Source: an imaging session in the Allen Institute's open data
# A motor cortex neuron that first followed its reward, then helped to bring it

For twelve minutes, one neuron in a mouse's motor cortex controlled a water spout. Its activity pulled the spout toward the mouth. Yet for the first five minutes, most of its bursts began after the water had arrived, typically by half a second, too late to be of use. Over the next five minutes they began before the water, and helped to bring it. Then the neuron fell silent, along with several neighbours, and every remaining trial failed.

The neuron never became much more active than it had been before the task. It was subdued at first, then recovered, and its bursts stopped waiting for the water. Whether the mouse learned to time them is less clear. A partner cell grew more active alongside it, and the pair was easy to restart just after a long burst. All of this comes from one session in one mouse.

## The circuit and the task

The cells lay 150 micrometres deep in primary motor cortex, in upper layer 2/3, of a thirsty, head-fixed, nine-month-old female. Neurons in this layer combine sensory and long-range input, connect with one another, and drive the deeper layers that command movement. The mouse carried the calcium indicator XCaMP-G, which brightens when a cell fires. The records do not say which cell class expressed it, so the cells could be excitatory or inhibitory. Of 30 hand-picked cells, 28 gave continuous signals. Activity is given here as brightness above each cell's own baseline.

Each trial began with a tone. The brighter the "conditioned neuron" became, the faster the spout advanced. If the spout covered 7 mm within ten seconds, a lick released water. After a three-second pause the spout withdrew and the next trial began, though after a success the neuron first had to be quiet. From trial 37 onward, the same brightness moved the spout 30% less. The mouse earned water on 41 of the first 50 trials and on none of the last ten. It licked ahead of the water from the first trial, so it probably knew the task already.

In published work on this task, mice raise the conditioned neuron's activity within tens of trials while most neighbours change little. Local connections change too, apparently routing activity from before the trial toward the cells that drive the spout (Daie and colleagues, 2026, bioRxiv preprint).

## Early rewards needed little from the neuron

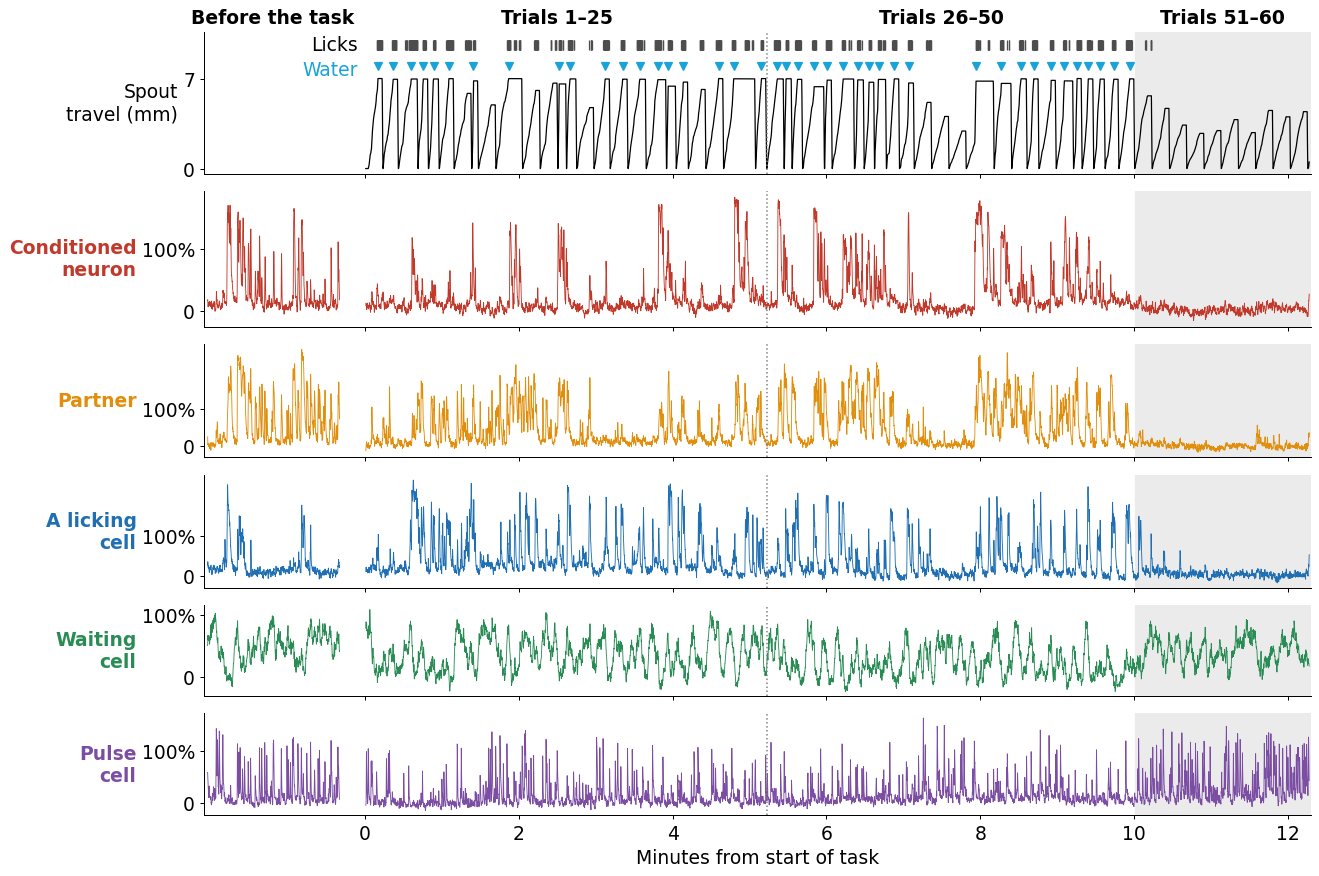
The figure shows the spout and five of the cells, before and during the task. The conditioned neuron alternated between long silences and large, flickering bursts. A burst here means a rise of at least 50% above baseline, with flares less than two seconds apart counted as one. Leaving out the briefest blips, there were 30 during the task. The median burst lasted 3.9 seconds, the longest lasted 15.5, and peaks reached about 180%.

The spout also moved between bursts. The neuron's resting glow sat about 9% above the level at which the spout began to advance. Until the task was made harder, that glow, with noise and small events, carried the spout at about 0.9 mm per second, enough to arrive in eight seconds. Seventeen of the 41 rewards came with no burst during the trial. In the first 25 trials, 83% of all spout travel happened outside bursts. The glow rose and fell with the quietest cells in the field (correlation 0.50), so some of it probably came from surrounding tissue.

In fact the neuron was less active in the early trials than it had been with no task at all. In a 103-second recording made beforehand, it was above burst level 19% of the time. Over the first 25 trials, pauses included, that share was 11%, and only 2% while the spout was under its control. Played through the same rules, its earlier activity would have been above burst level for 7% of trial time and won every trial, in a median of 5.7 seconds. The real trials took 8.6 seconds, and six failed.

Selection may explain some of this gap, since the neuron was probably chosen for being lively. My guess at the rest is that the neuron belongs to some movement that the mouse withholds while it waits for an approaching spout.

## The bursts stopped waiting for the water

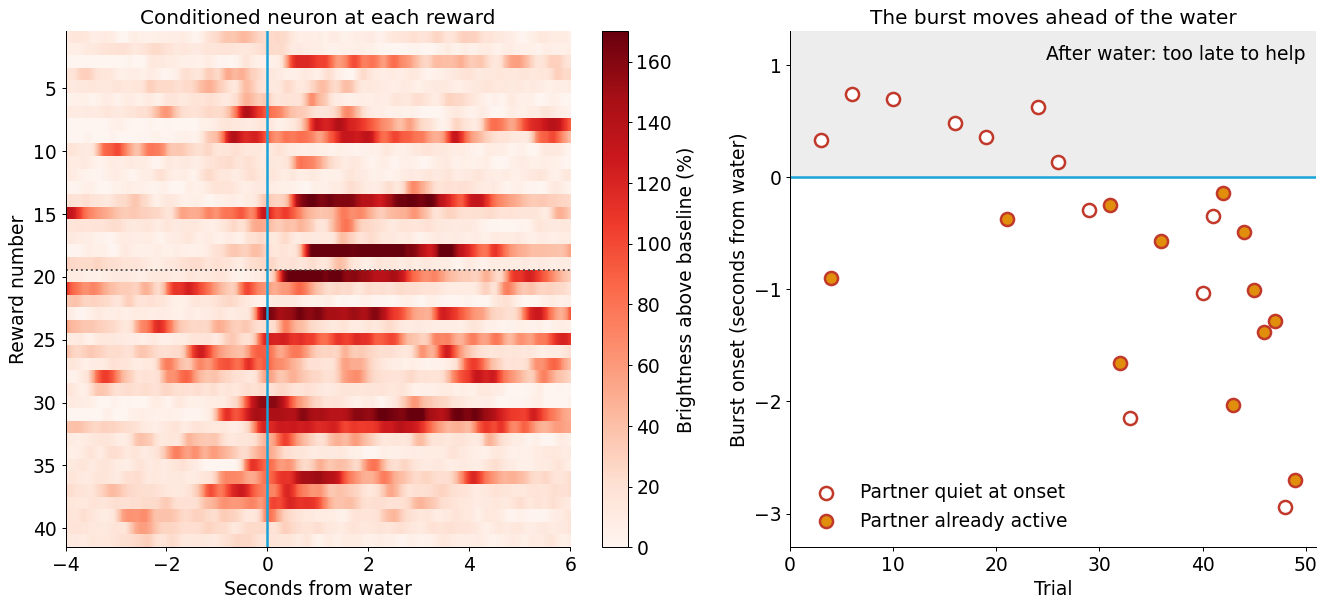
On the left, each row is one reward, and the dotted line separates trials 1–25 from trials 26–50. On the right is the onset of each fresh burst, meaning one that began between the tone and two seconds after the water.

In trials 1–25, six of eight fresh bursts began after the water, with delays of only 0.3 to 0.7 seconds. In trials 26–50, 15 of 16 began before it. The median onset moved from 0.4 seconds after the water to 1.0 second before (rank correlation with trial number −0.74; p < 0.001 against shuffled order). Trials with a burst while the spout was under control, including bursts left over from before the tone, rose from 6 of 25 to 18 of 25.

The bursts also advanced relative to the tone, from 8.7 to 5.1 seconds. The shift began before the task was made harder, although the slower spout would then have lengthened the lead. Its direction was the same for burst thresholds from 30% to 100%, but it was not significant at those extremes. None of 11 other active cells advanced significantly.

The later timing need not be anticipation, because any burst during a trial hastens the water. Played through the same rules, activity from before the task put 92% of its fresh bursts ahead of the water, with a median lead of 0.7 seconds. It is the early pattern, with bursts held back until drinking, that chance does not explain.

The amount of activity changed too. Time above burst level nearly doubled, to 21% over trials 26–50, close to the 19% before the task. Average brightness in the two seconds before water rose from 25% to 40% above baseline (p = 0.005), though unevenly from trial to trial. The neuron remained at least as bright after the water as it had been. The benefit was modest. Successes rose from 19 to 22 per 25 trials and the median trial shortened from 8.6 to 6.2 seconds, with neither change significant.

This looks like an existing activity pattern being released during the trial. One possible mechanism is that a movement first made while drinking came to be made earlier, and was then reinforced because it brought the spout in. Strengthened local input would give the same picture. So would a simple return to the neuron's usual bursting, so learning remains unproven.

## A partner cell grew more active before the water

One neighbour was tied to the conditioned neuron more closely than the rest. Their activity correlated at 0.61 during the task, against about 0.5 for the next closest cell and 0.16 for the median neighbour. The tie was there before any reward, at 0.78, when several other cells also reached 0.6 to 0.7.

The relationship was lopsided. When the conditioned neuron was above burst level, so was the partner 88% of the time, against 36% over the first 50 trials as a whole. When the partner was active, the conditioned neuron joined only 38% of the time. They were probably not one cell measured twice: each sometimes fired without the other, and their frame-to-frame noise was unrelated (correlation 0.02).

The change during the task was not confined to the conditioned neuron. The partner's brightness in the two seconds before water doubled, from 53% above baseline in trials 1–25 to 103% in trials 26–50 (p = 0.004).

As the filled circles above show, the partner was quiet at the start of all seven bursts that followed water, and already active at the start of 12 of the 17 that preceded it (p = 0.005, for a pattern noticed after the fact). But it was often active before water anyway, about 55% of the time at matching moments when the conditioned neuron stayed quiet. Its activity therefore did not reliably foretell a burst.

My guess is that the two cells share an input, to which the partner responds more readily, and that this input grew stronger during trials. The bursts that followed water may have been started by another route. Correlation cannot show whether the two cells are connected.

## A long burst left the pair easy to restart

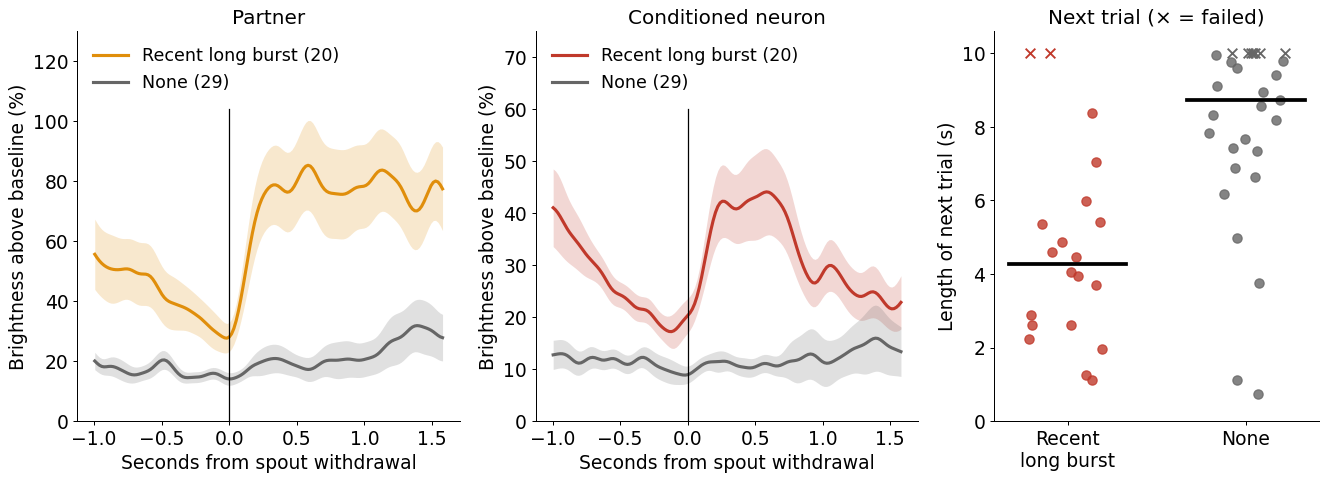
The spout withdrew about 0.7 seconds before each tone, and the pair's response depended on its recent past. Before 20 of 49 withdrawals, the conditioned neuron had spent more than two of the previous ten seconds above burst level. Both cells had dimmed by the time the spout moved, though not fully to rest. The partner then jumped by more than 30 percentage points on 11 of these 20 occasions, and its average response was half complete in 0.15 seconds. Without a recent long burst, it jumped on only 3 of 29 (p = 0.001). The conditioned neuron jumped on 6 of 20 and on none of 29.

Flickering cells often rebound by themselves, but that accounts for only part of this. In similar lulls with no withdrawal, the partner rose by no more than about 10 points on average, against 47 after a withdrawal. News of the withdrawal also seems to have reached the circuit in both conditions, because a third cell responded about equally in each, by 17 and 14 points.

Trials that followed a long burst lasted a median of 4.3 seconds, against 8.7 for the others, and the difference held in both halves of the working period. Leftover glow helped, since between flares the neuron sat 21% above baseline in those trials and 8% in the others. The mouse gained nothing by it. A long burst also delayed the start of the next trial, so a full cycle averaged 11.9 seconds with one and 12.0 without.

Fourteen of the 20 withdrawals came within two seconds of the last flare, so they may have rekindled a burst that had not quite ended. The cause could be lingering excitability in the local network, or simply a mouse still poised to repeat a movement. Either way, a fast trial in this session often reflected what had happened before the tone. No cell brightened significantly to the tone itself, though the withdrawal just before it could have masked a response.

## A third of the cells brightened strongly with licking

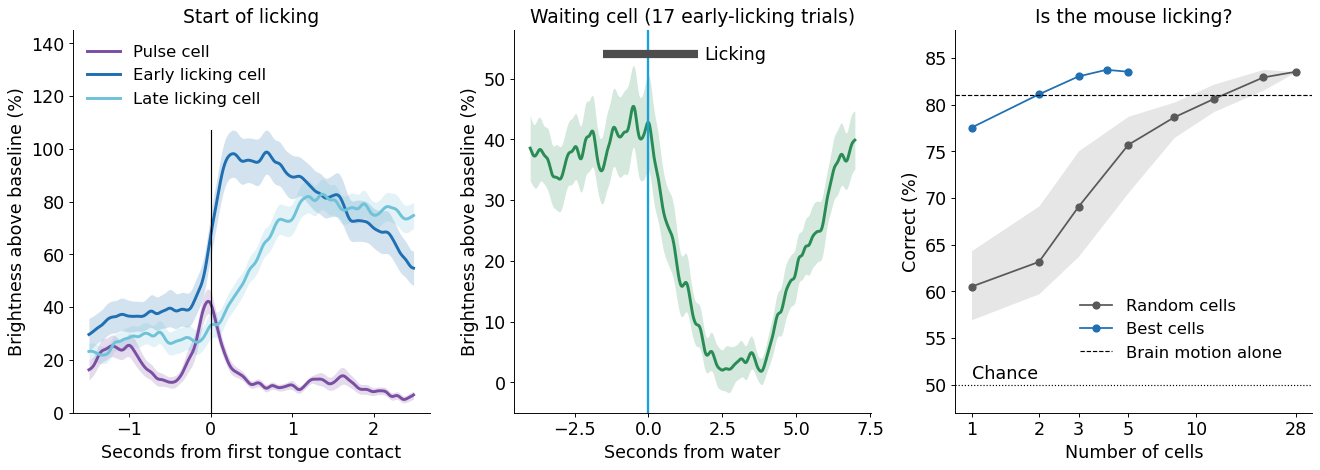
The mouse usually first touched the spout about a second before the water, with 1.9 mm still to go. Around the start of licking, 22 of the 28 cells brightened more than at randomly shifted times (p < 0.01). Many of these changes were small enough to be background, since the eleven quietest cells rose by about 5 points. Nine cells rose by more than 20 points: the conditioned neuron, its partner, and seven "licking cells" that rose by 24 to 65.

They came on in order (left panel). The licking cells reached half their peak between 0.14 seconds before first contact and 0.46 seconds after. Five cells in the field were significantly brighter in the last 0.3 seconds before contact, among them the conditioned neuron and its partner. The conditioned neuron brings the spout within reach, so the pair's lead is partly built in. The tongue also moves before it touches, so even the early cells may accompany the movement rather than prepare it.

Few cells were needed to tell whether the mouse was licking in a given quarter of a second (right panel). On held-out trials, with licking and non-licking weighted equally, the best cell was right 78% of the time, the best three 83%, and all 28 cells 84%. Five random cells reached 76%, and the conditioned neuron alone 61%. Chance was 50%. Such redundancy suggests that a common movement signal reaches many of these cells. It need not concern only the tongue, since the strongest licking cell also burst before the task.

Brain motion is a serious rival here. Licking displaced the tissue by roughly 2 to 4 micrometres, and displacement alone identified licking 81% of the time. Accuracy by itself therefore proves little. The large responses do appear to be neural, because they persisted, at reduced size, when no sideways shift was detected. The strongest licking cell then averaged 60% above baseline during licking and 24% otherwise.

## Two cells went quiet, at different moments

The "pulse cell" gave brief, sharp events, about 23 per minute away from licking. It fired around the first tongue contact in 22 of 51 bouts, twice the chance rate, and its average rise came 0.15 seconds ahead of contact. It then all but stopped, giving four events in 134 seconds of sustained licking. This was also the cell that responded to spout withdrawal whatever the pair had been doing. It may mark the start of small movements, or whisker contact with the spout, and be inhibited once rhythmic licking takes over.

The "waiting cell" was slow and active most of the time. It dimmed after 40 of the 41 rewards, on average from 38% above baseline to 2%, and stayed low until about five seconds after the water. On 17 trials the mouse began licking at least 1.3 seconds early (middle panel). The cell held its level through that licking, at 36% before and 41% during, and fell only when water came. It remained dim after the tissue had moved back into place, which argues against a motion artefact.

It was not a pure reward signal, because five long bouts of dry licking also lowered it, by about 25 points. It may reflect a posture or a state of readiness that drinking interrupts. Elsewhere in mouse sensorimotor cortex, reduced activity is known to help hold back premature licking (Esmaeili and colleagues, 2021, Neuron), but nothing here shows that either cell has such a role.

## The pair fell silent and the rewards stopped

The shaded end of the first figure follows eleven successes in a row. The conditioned neuron gave its last burst 15 seconds before the final reward and 32 seconds before the final lick. It gave none in the remaining two and a half minutes. Earlier gaps between bursts had lasted up to 49 seconds, and the partner stayed active until the final reward, so it is unclear whether the cells or the mouse stopped first.

The silence spread beyond the pair, and went beyond the absence of licking. Compared with earlier periods without licking, the partner fell from 13 events per minute to 0.5. Two licking cells fell from 8 to 1 and from 5 to none, and three more cells lost about two-thirds or more of their events. Yet the waiting cell kept its level, and the pulse cell rose from 23 events per minute to 30. The quietest cells drifted up or down by as much as 14 points but were unchanged on average, so general fading or loss of focus is an unlikely cause. The conditioned neuron and its partner had also gone quiet during failed trials 38 and 39, just after the task became harder. That lapse ended with the longest unbroken burst of the session.

Mice are known to switch between engaged and disengaged states that last minutes and track arousal (Hulsey and colleagues, 2024, Cell Reports). Such a switch is the simplest explanation, though pupil size was not available to confirm it. The task may also have deepened the lapse. The neuron's resting glow dropped by 11% from its level in the preceding run, which could partly reflect a small shift of the tissue. In the last nine trials the spout covered only 2.7 to 4.7 mm, short of the roughly 5 mm at which the mouse usually first touched it. At the original, easier setting, five of the nine would have passed that point. A quiet circuit and a slower spout together removed the licking and water that had often accompanied the neuron's bursts.

## What this session adds

In this small patch of cortex, whatever control the mouse gained seems to have drawn on existing parts: a neuron that already burst before the task, a partner that was already coupled to it, and a state that lingered between trials. The success rate alone would have hidden nearly all of this, because the resting glow won many trials unaided.

The largest unknown is the body. The mouse sat in a tube, so there was no running to measure, and forelimb, whisker and jaw movements were not available. If the conditioned neuron reports one particular movement, the start of that movement should have crossed from after the water to before it between about trials 24 and 31. If no movement did, a change within the brain becomes the better explanation.

